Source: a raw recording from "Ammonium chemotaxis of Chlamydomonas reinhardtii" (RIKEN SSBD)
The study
The authors place swimming green algae in ammonium-free liquid between two 20 mm agarose blocks, one with 21 mM NH4Cl and one without, and photograph the dishes as a gradient forms by diffusion over 24 h. Wild-type strains, motility, phototaxis and ammonium-transport mutants, and AGG1 transgenic lines are compared.

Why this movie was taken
It is one of two pf14 experiments in the set. pf14 (CC-613) has paralysed cilia lacking radial spokes. Two dishes of live cells are seen from above in colour. Left: blocks at left and right; which holds ammonium is not marked. Right: no blocks, a phototaxis assay under one-sided light (inferred from file names; direction unknown). Green is the algae's own pigment and reflects local cell density, whether from movement or growth; single cells are not resolved. Of 7 frames on a 3 h grid, only 1, 4 and 7 are photos, at 0.0, 7.6 and 19.5 h from the first photo, itself nominally 3 h after setup (setup and 6 h photos missing); the others are black. About 240 µm/pixel, estimated from the nominal 100 mm dish. Dishes were cropped, centred, rescaled and tiled; small shifts remain, and exposure, tint and glare vary.

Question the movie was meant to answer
Does the distribution of green in dishes of this paralysed-cilia mutant change over time, with blocks or under one-sided light, and if so where?

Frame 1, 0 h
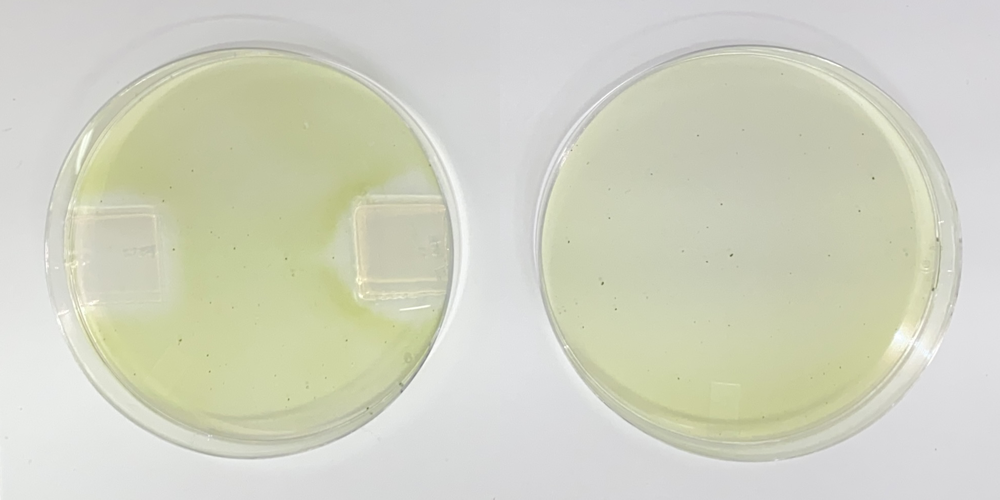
Chlamydomonas normally swims with two beating cilia, driven by axonemal dynein motors; radial spokes help regulate those motors, and steering depends on adjusting the two cilia's beats. pf14 lacks radial spokes, so its cilia are paralysed. Ammonium is a nitrogen source that wild-type cells can approach by swimming. This experiment asks whether a population without that propulsion still redistributes as ammonium diffuses from one block, or under one-sided light in the block-free dish. Cells that cannot swim should mostly sink and stay put unless liquid carries them; division or pigment changes could also alter the green.

About 3 h after setup, the block dish is already patterned. Cells are sparse in pale zones about 5 mm wide in front of both blocks, and a denser band borders the clearing around the right-hand block, flaring along its flanks. Because only one block holds ammonium, clearing around both argues against a purely ammonium-driven response. The setup photo is missing here, but in a second pf14 dish cells lay close to both blocks at setup and had cleared from both 2.8 h later. Clearing therefore probably follows block placement over hours, with slow liquid flow around the blocks carrying cells away. In the light dish, cells remain widely spread and already look about half as green as in the block dish, with somewhat stronger green toward the lower edge; uneven lighting, viewing angle or initial settling could explain that, so it is not evidence of phototaxis.

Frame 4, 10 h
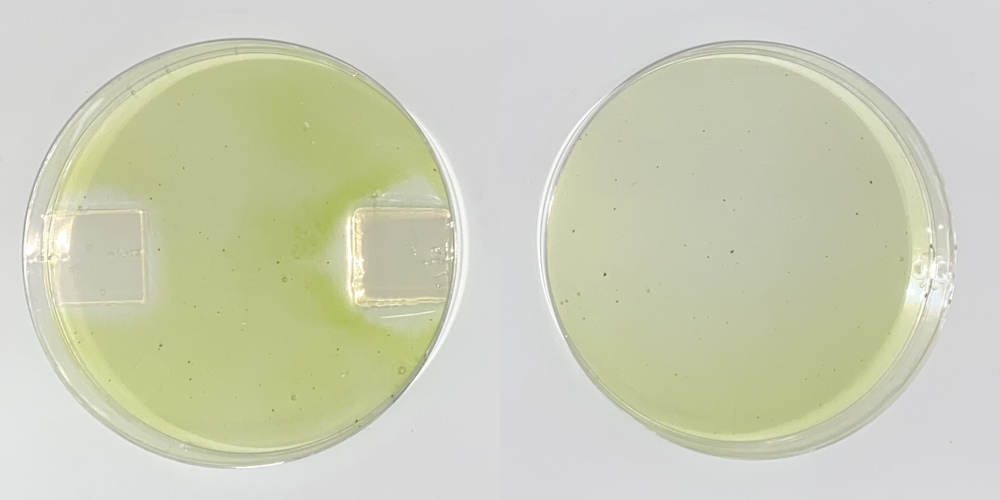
The block dish becomes more lopsided over the 7.6 h between photos: cells or their pigment are now denser around the right-hand block. The band bordering its clearing has broadened into a mottled patch facing the dish centre, and a green sector extends beyond the block's upper flank, while the half near the left block stays more even. Green rises about 1.5-fold across the open liquid, against 1.2-fold in the light dish of the same photo, and no region pales. Exposure alone is therefore a poor explanation, and so is simple gathering, which should deplete the places cells left.

Both clearings persist at about their earlier width, so cells have not refilled them, as expected without swimming. If the right block holds ammonium, released nitrogen may be supporting division or chlorophyll synthesis nearby, which fits the net gain. Slow liquid flow could also carry loose cells, and the uneven sector hints at it. Surface gliding is less likely to set the direction: paralysed pf18 cells, which still glide, showed no ammonium chemotaxis in a flow-free assay (PMC11621555).

In the light dish, cells remain widely spread, with no clear one-sided gathering.

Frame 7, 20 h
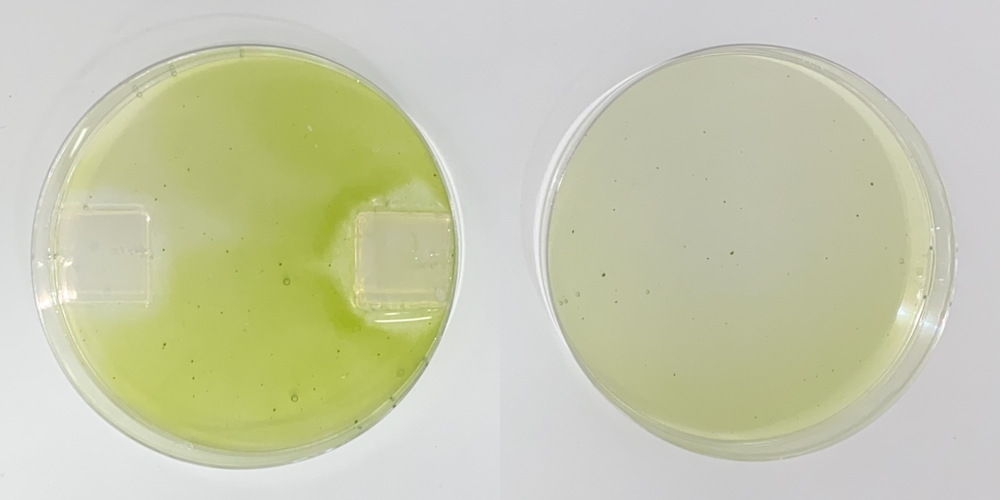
Cells in much of the block dish have become far greener over these 12 h, and the pattern is no longer just a halo around the right-hand block. Dense green now fills the sector above that block and sweeps across the lower half of the dish almost to the left block. The upper-left quarter has hardly changed, and a pale tongue runs from the left clearing toward the centre.

The open liquid averages about 1.8 times greener while almost no area pales, so redistribution alone is unlikely: cells are probably dividing or making chlorophyll. The ungreened upper left shows that the response depends on position within one dish, a closer comparison than the light dish, which stays pale but was paler from the start. Ammonium from the right block is the likely trigger. In other work, nitrogen-starved cells given ammonium recovered their chlorophyll within about 24 h (PMC4320484).

The greening reaches about 5 to 6 cm from the right block above and below the midline, but only about 3 cm along it. Diffusion from the block should reach farther along the midline than that, so slow liquid flow probably spread nutrient, loose cells or both in two lobes. The tongue is the gap between them: its green is nearly the same as before, so it lagged rather than lost cells.

The left clearing remains nearly empty. The right one keeps its outline but has taken on a faint green tint, so a few cells may have drifted or divided there; scattered light could add to it. Nothing here requires ciliary swimming. Under one-sided light, cells still show no clear new gathering.

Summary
*Chlamydomonas* normally reaches ammonium by swimming. pf14 cells lack the radial spokes needed for normal ciliary beating, so they should settle and move mainly with the liquid. At the first photo (0 h, nominally 3 h after setup), cells were already sparse around both blocks, and a denser band bordered the clearing around the right-hand block. By 7.6 h, green had deepened around that block and in a sector beyond its upper flank. By 19.5 h, dense green filled that sector and much of the lower half, while the upper-left quarter hardly changed and a pale tongue was left between the two green lobes. The left clearing stayed nearly empty; the right one kept its outline but gained a faint green tint. Cells in the block-free dish stayed widely spread and pale. Green increased with almost no matching loss elsewhere, so the best-supported guess is that ammonium from the right block promoted division or chlorophyll synthesis, while slow flow spread nutrient, cells or both. The photos cannot tell division from pigment, and the ammonium block is unmarked.

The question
The movie answers this partly. With blocks, the green distribution clearly changes: the photos at 0, 7.6 and 19.5 h show growing enrichment around the right-hand block, then across the upper-right and lower regions, with relative paleness toward the upper left. Contrast within the dish supports this despite varying exposure. Under one-sided light, the same three photos show no convincing redistribution; the stronger lower-edge green was present from the start and kept about the same ratio to the centre, and light direction is unknown. The net gain in green points to growth or pigment rather than gathering alone, but transport may shape it. It is therefore not evidence of chemotaxis, and missing photos hide its origin and intermediate steps.

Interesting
1. Cells green strongly only on the right-block side and lower half of the block dish; the far upper left does not. This could be recovery from nitrogen limitation, with ammonium supporting chlorophyll synthesis or division. Confidence is moderate: the within-dish contrast is good evidence, but the light dish is a weak control, already about half as green in the first photo. Cell counts and chlorophyll per cell, with two ammonium-free blocks as control, would test it.

2. The greening spreads in two lobes, 5 to 6 cm from the right block but only about 3 cm along the midline. A second pf14 dish shows similar lobes by 24.6 h. Flow, perhaps driven by denser salt solution or warming, could carry ammonium or loose cells; diffusion alone should not lag along the midline. Confidence is moderate for flow, low for its driver. Dye and neutral beads, or thickened medium, would reveal it.

3. Clearings persist around both blocks, even as surrounding cells green. In the second pf14 dish they were absent at setup and present by 2.8 h, so cells probably leave after the blocks are placed, at the ammonium-free block too. Slow flow followed by settling could explain this. Confidence is moderate for formation after placement and weak refilling, low for the mechanism. Close-interval imaging from block placement, comparing wild type, dead pf14 and a gliding-defective pf14 strain, would help.

